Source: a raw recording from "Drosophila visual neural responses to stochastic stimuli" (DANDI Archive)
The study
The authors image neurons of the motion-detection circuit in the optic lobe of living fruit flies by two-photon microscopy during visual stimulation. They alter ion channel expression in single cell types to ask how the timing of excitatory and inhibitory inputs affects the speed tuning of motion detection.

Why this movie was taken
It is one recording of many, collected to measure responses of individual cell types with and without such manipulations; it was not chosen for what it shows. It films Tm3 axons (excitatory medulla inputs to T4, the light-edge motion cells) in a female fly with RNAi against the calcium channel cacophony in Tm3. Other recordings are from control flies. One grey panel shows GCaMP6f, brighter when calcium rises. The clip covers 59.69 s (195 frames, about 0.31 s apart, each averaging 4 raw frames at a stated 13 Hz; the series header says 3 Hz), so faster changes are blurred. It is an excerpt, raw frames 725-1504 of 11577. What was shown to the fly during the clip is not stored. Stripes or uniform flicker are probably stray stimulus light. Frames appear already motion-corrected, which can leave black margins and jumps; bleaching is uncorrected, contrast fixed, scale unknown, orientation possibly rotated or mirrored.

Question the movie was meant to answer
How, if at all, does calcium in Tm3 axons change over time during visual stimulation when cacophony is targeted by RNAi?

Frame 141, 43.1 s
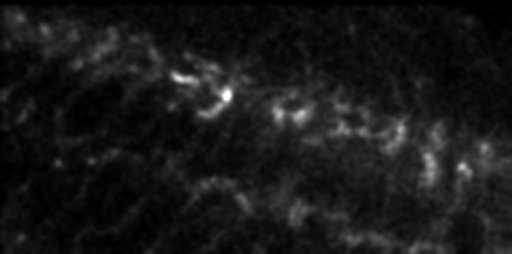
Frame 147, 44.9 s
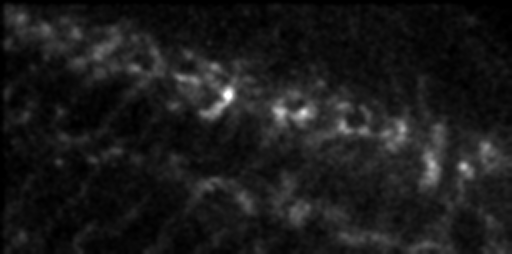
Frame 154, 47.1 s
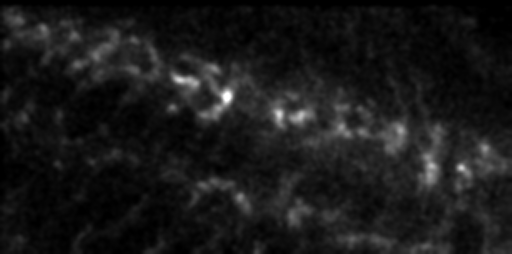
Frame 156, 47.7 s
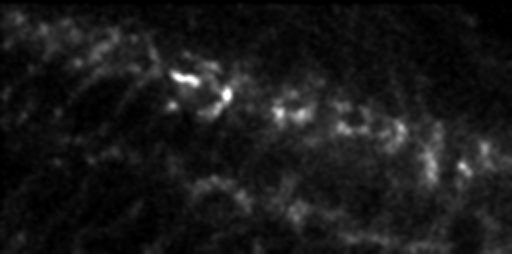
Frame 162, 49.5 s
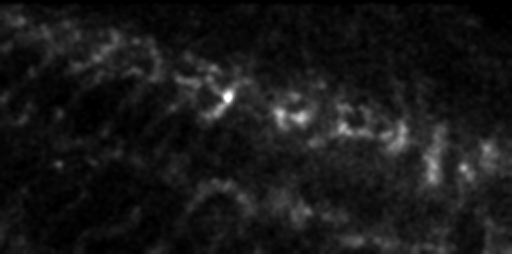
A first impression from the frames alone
One Tm3 branch shows two large local calcium transients with different kinetics and no background step. The frames show this process rising to about three times rest at 43.1 s and about five times rest at 47.7 s. It fades in place each time, while the adjacent varicosity and the close pair stay nearly steady. The first rise peaks within two frames. The second climbs for about a second, and a nearby bouton follows the same time course. Rise and decay without a general change of outline favour calcium over refocusing. That such large entry persists in a cell targeted by cacophony RNAi is notable: weak knockdown, another channel or store release could explain it. The longer second climb could reflect a repeated or prolonged input (inference).

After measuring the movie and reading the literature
One motion-circuit branch flares twice, neighbours mostly quiet
In one clip of a fly whose Tm3 visual neurons carry RNAi against a calcium channel, one short branch brightened about threefold and then fivefold within five seconds while most nearby tissue barely changed; why it did so, and whether the RNAi matters, was not tested.

The tests that would settle the cause could not be run: no stimulus log, z-stack, raw-rate trace, rest of the recording or measure of knockdown is available. What follows is two events in one branch of one fly.

Tm3 neurons carry light-increment signals to T4, roughly column by column. In this clip the labelled arbors are mostly quiet until a light step at frame 178-179, with one exception in the left columns near frame 129. Against that, one short process rises to 3.2 times rest at 43.1 s and at least 4.8 times rest at 47.7 s, where 26 of its pixels clip, on a baseline scatter of 7.5%. Of 72 nearby tissue patches, none rises by half at the first peak and two at the second. Neighbours are not perfectly flat: ring-top, lower-layer and right-hand regions reach about 1.3, and the varicosity is partly clipped, so its steadiness says little.

The outline repeats (r 0.93), shifts stay near a pixel and do not track the signal. This favours calcium. Against it, the branch is hardly visible at rest (r 0.09-0.15 with the resting image), so a process slipping into focus is not excluded, only unlikely given quiet neighbours. Averaging four raw frames blurs kinetics and the excerpt hides recurrence, but neither can create a local rise lasting several frames.

The first reader's details need adjusting. The rises differ, two against five frames, and the falls differ (1.2-2.2 s against about 0.6-0.8 s), but the first fall contains another bump at frame 147, so this looks like a short burst. The bouton matches the branch better than any of 573 other patches, yet in event 1 it shows only a weak late plateau.

Cause is inference. Left columns rise before the branch, and another RNAi fly filmed at an overlapping stage shows moving patch responses, which suits a local stimulus; no later columns follow, which does not. Spontaneous activity remains equally possible. Smaller or shorter local transients occur in 2 of 5 other clips, one RNAi and one control, with more image motion; an equal burst occurs in 0 of 5. Large responses in another RNAi fly show that this label is compatible with strong signals, so nothing ties the event to cacophony.

The source paper could not be opened; the record does not mention such events. The nearest paper opened reports local columnar GCaMP6f responses in other medulla neurons. The economical reading is one columnar arbor briefly active: real, and of modest interest.

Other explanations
1. Axial movement bringing an out-of-plane process into focus: 8%. For: branch barely visible in the resting image (outline r 0.09-0.15); no z-stack. Against: nearby patches steady (0 and 2 of 72), same outline twice, shifts small, graded rise and fall.
2. Registration jump, stray light or averaging: under 2%. Shifts up to 1.1 px, no step in the dark corner at the events; averaging and excerpting can only blur or cut, not make, a multi-frame local rise.
3. Different cell or cell type from driver leak: about 6%. For: one arbor, no lower-layer partner. Against: lies within the labelled layer. Not testable.
4. Store release or cacophony-independent entry confined to the branch: about 4%. For: confined, slower first fall. Against: that fall contains a second bump (f147) and its tau depends on window (1.2-2.2 s); a control fly shows local transients too.
5. Two overlapping branches with separate timing: compatible with the main reading. For: left end leads in event 1. Against: outlines match, r 0.93. Unresolved.

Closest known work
Nearest opened: PMC13211874 (passages): C2/C3 columnar neurons with GCaMP6f give a transient then plateau to ON flashes and have receptive fields of about 15-18 degrees. Same: spatially local columnar calcium responses in the medulla. Differs: cells, known stimulus, no cacophony RNAi. Left as new: only that one such local burst was seen in one Tm3-labelled branch in a cacophony-RNAi fly.
PMC5435463 (passages): T4 inputs across columns in M10, including Mi1 and Tm3; anatomy, no calcium.
PMC7655108 (passages): Tm3 input on T4 dendrites; cacophony mediates presynaptic calcium influx; no Tm3 recordings.
PMC11828482 (passages): fewer cacophony channels, less presynaptic calcium influx inferred at the larval neuromuscular junction; channels also outside active zones.
PMC7485980 (passages): L1/L2 GCaMP6f and serotonin; nothing on single-branch events in the passages.
PMC9474608: source, not openable.

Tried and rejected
Periodic stimulus in the main clip: other clips cycle at about 32 frames (r 0.93 in rec_15982319); main has no such peak. Moving sweep across columns: left columns at f129, branch at f141 and f156, none later. Lower-layer partner: none in the correlation map; the one distant patch with r above 0.6 is at y 211, x 236, r 0.64, not followed up. Two-component split: components varied with small row shifts, not used. f179 and f195 brightenings excluded: broad, f179 with the light step. Counting events in control versus RNAi: rejected, as clips cover different protocol phases and motion differs.

